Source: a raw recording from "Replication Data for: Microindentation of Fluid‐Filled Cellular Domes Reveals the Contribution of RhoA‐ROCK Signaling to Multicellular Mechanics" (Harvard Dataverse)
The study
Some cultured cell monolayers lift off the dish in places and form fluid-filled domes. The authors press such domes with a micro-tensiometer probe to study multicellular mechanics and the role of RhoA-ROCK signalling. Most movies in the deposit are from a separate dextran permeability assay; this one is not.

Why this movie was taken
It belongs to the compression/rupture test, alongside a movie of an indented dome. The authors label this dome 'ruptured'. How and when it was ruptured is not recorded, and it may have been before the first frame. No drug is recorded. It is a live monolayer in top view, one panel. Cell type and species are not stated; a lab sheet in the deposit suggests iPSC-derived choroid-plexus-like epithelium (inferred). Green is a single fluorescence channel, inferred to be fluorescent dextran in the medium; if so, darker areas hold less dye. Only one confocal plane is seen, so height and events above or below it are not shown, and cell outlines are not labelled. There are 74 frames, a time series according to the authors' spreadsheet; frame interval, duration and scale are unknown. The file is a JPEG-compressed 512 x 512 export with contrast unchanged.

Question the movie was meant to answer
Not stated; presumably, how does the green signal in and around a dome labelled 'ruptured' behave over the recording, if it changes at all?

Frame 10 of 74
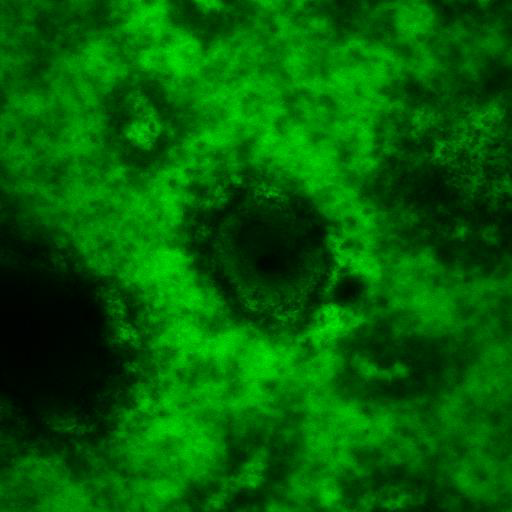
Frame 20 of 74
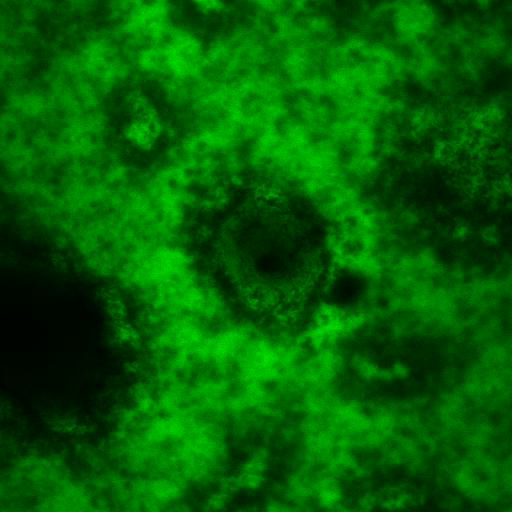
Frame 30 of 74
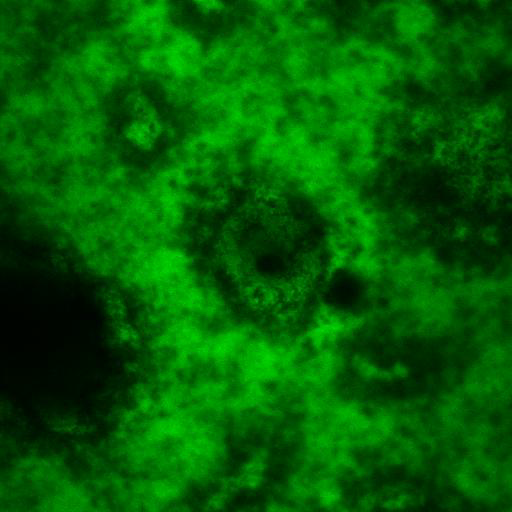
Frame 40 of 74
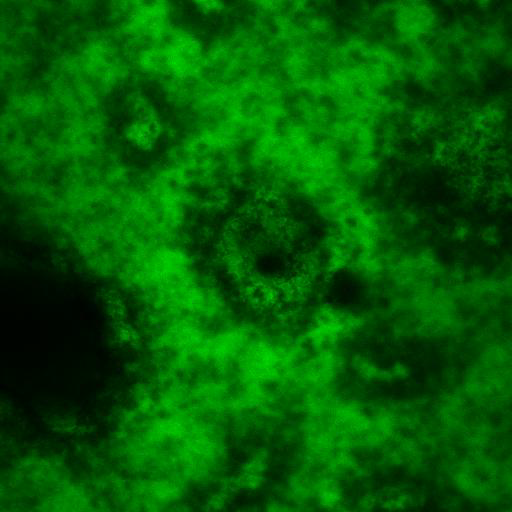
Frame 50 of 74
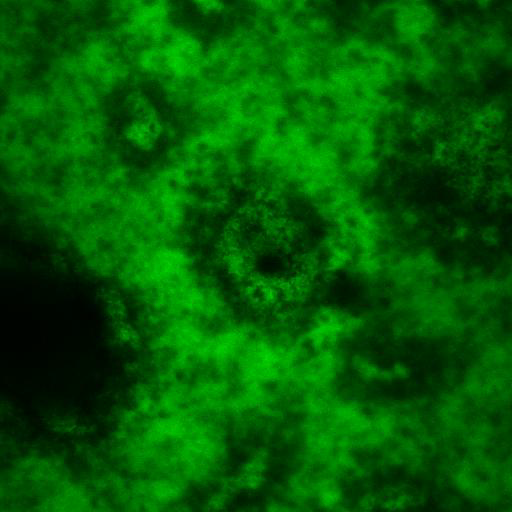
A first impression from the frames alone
The dome interior acquires fixed granular texture that moves inward inside a nearly fixed base. Seen: the smooth dark interior of frame 1 becomes granular from the margin inward. The grains move as a connected pattern, then stop, while the outer base stays largely in place. Established: fluid mixing would blur rather than preserve texture. Inference: a slackening roof is sinking into the optical plane with its edge still anchored, so the dome loses height rather than footprint. A second possibility is dye entering spaces between roof cells as junctions loosen. Both may contribute.

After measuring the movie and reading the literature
Ruptured dome's surface draws inward, edge stays put
In one blister of cultured cells labelled as ruptured, grainy detail appears inside the dark dome and slides together towards the middle, ever more slowly, while the area just outside stays in place, which fits, but does not prove, a stretched roof slackening and sinking.

What cannot be tested comes first: there is no z-stack, cell label, inhibitor, time scale or second ruptured dome, so sinking and its cause are inferred from one dome in one optical plane.

Cultured epithelia pump fluid beneath themselves and lift into domes whose stretched roofs balance the pressure (PMC10690596). In this dome, labelled ruptured, the first reader saw the smooth dark interior turn grainy, the grain move inward and stop, and the base stay put.

The pixels mostly agree. Texture at r 25-40 px rises sevenfold while background texture falls slightly. Brightening reaches half earlier near the margin than in the core in 12 of 12 sectors. All 136 tracked points at r 32-56 move inward, by about 5 px, as do 46 of 46 in non-overlapping windows. Beyond r 95 the median is near zero. A pattern held still but brightened in the measured way gives no motion.

Some results go against the wording. Change starts at frame 1. Motion decays rather than stops. Two lower inner sectors do not move inward, and five of eleven sectors at r 80-95 still move in by 1.4-2.7 px, so the anchored edge is uneven and only the zone beyond it is steady.

What moves it? Inside, fine detail gains more contrast than coarse detail, as when a surface comes into focus; the margin loses contrast, and the surroundings hardly change. The exchange is seen in 12 of 12 sectors. It argues against focus drift and suggests that the roof sinks locally. But the displacement map does not choose: a flattening cap fits to 1.06 px and simple in-plane contraction to 0.97. I therefore put sinking with slackening at about 60% and in-plane contraction at 20%. Dye entry probably contributes, since the margin brightens faster than the pattern moves, but alone it would not move the texture. Apparent motion from an oblique surface crossing the plane could inflate the 23-31% projected area loss.

The intact indented dome neither brightens nor gains lasting grain, and its brief compression reverses. That is the expected contrast, but contrast settings differ and its surround is saturated.

The source paper could not be opened; the record does not describe this behaviour. The nearest paper opened, PMC10690596, reports stretched domes that shrink and swell. A ruptured dome deflating is therefore expected. What remains is a displacement profile for one dome, not found in ten searches of open papers.

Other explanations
1) Contraction of the roof in its plane (active actomyosin or passive recoil) with little height loss: about 20%. For: fits displacement as well as or slightly better than the cap (0.97 against 1.06 px); projected area loss of 23-31%. Against: detail sharpens inside while the margin loses contrast. No inhibitor movie exists.
2) Dye entry, uptake or binding alone revealing a stationary texture: about 10% as sole cause. For: interior brightens about fourfold; r 40-50 brightens with tau 18 frames against 35-42 for motion, so part of the brightening is not explained by motion; dye filling could also lower margin contrast. Against: the stationary null gives no motion; uniform filling would dilute normalised contrast, which rises.
3) Oblique surface passing through the plane, so that features only appear to move: about 5% as sole cause. It requires height change, so it supports sinking but would make the pixel displacements and area loss overestimates of tissue strain. Not tested.
4) Debris or a probe pressing the roof: about 3%. A dark spot stays near (263,270), moving about 2 px, and convergence lies near it; identity unknown. A dark blob at right grows then fades.
5) Whole-field drift, focus change or bleaching: under 2%.

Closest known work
Nearest: PMC10690596 (opened and searched within for selected words, not read whole), AFM of MDCK domes. Same: dome cells are stretched, tension balances lumen pressure, domes swell and shrink slowly even untreated, and gradually contracted under latrunculin A or blebbistatin. Differs: no ruptured dome, dye or displacement field in the passages seen. PMC10329037 (opened, searched for deflation words): stress maps of pressurised curved epithelia; passages seen mention buckling only as an excluded factor. Latorre et al. 2018, cited by PMC10690596, was not found by search and not opened. Left as new: a displacement profile of one ruptured dome.

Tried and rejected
First radial profiles used a wrong centre (y 285) and were redone (corrected). Automatic dark-ring tracking failed in several sectors because the interior was as dark as the ring. A moving brightness front mimicking displacement was rejected with a stationary null. Overlapping windows and centre choice were tested and do not create the result. The cap fit was dropped as evidence for sinking after an in-plane model fitted slightly better. Processing: 3-frame running mean, smoothing and local normalisation before tracking; the still-pattern null used the same local normalisation and matching, with a similar frame mean. JPEG export cannot plausibly give directed motion of 5 px confined to the dome (inference). All searches used.

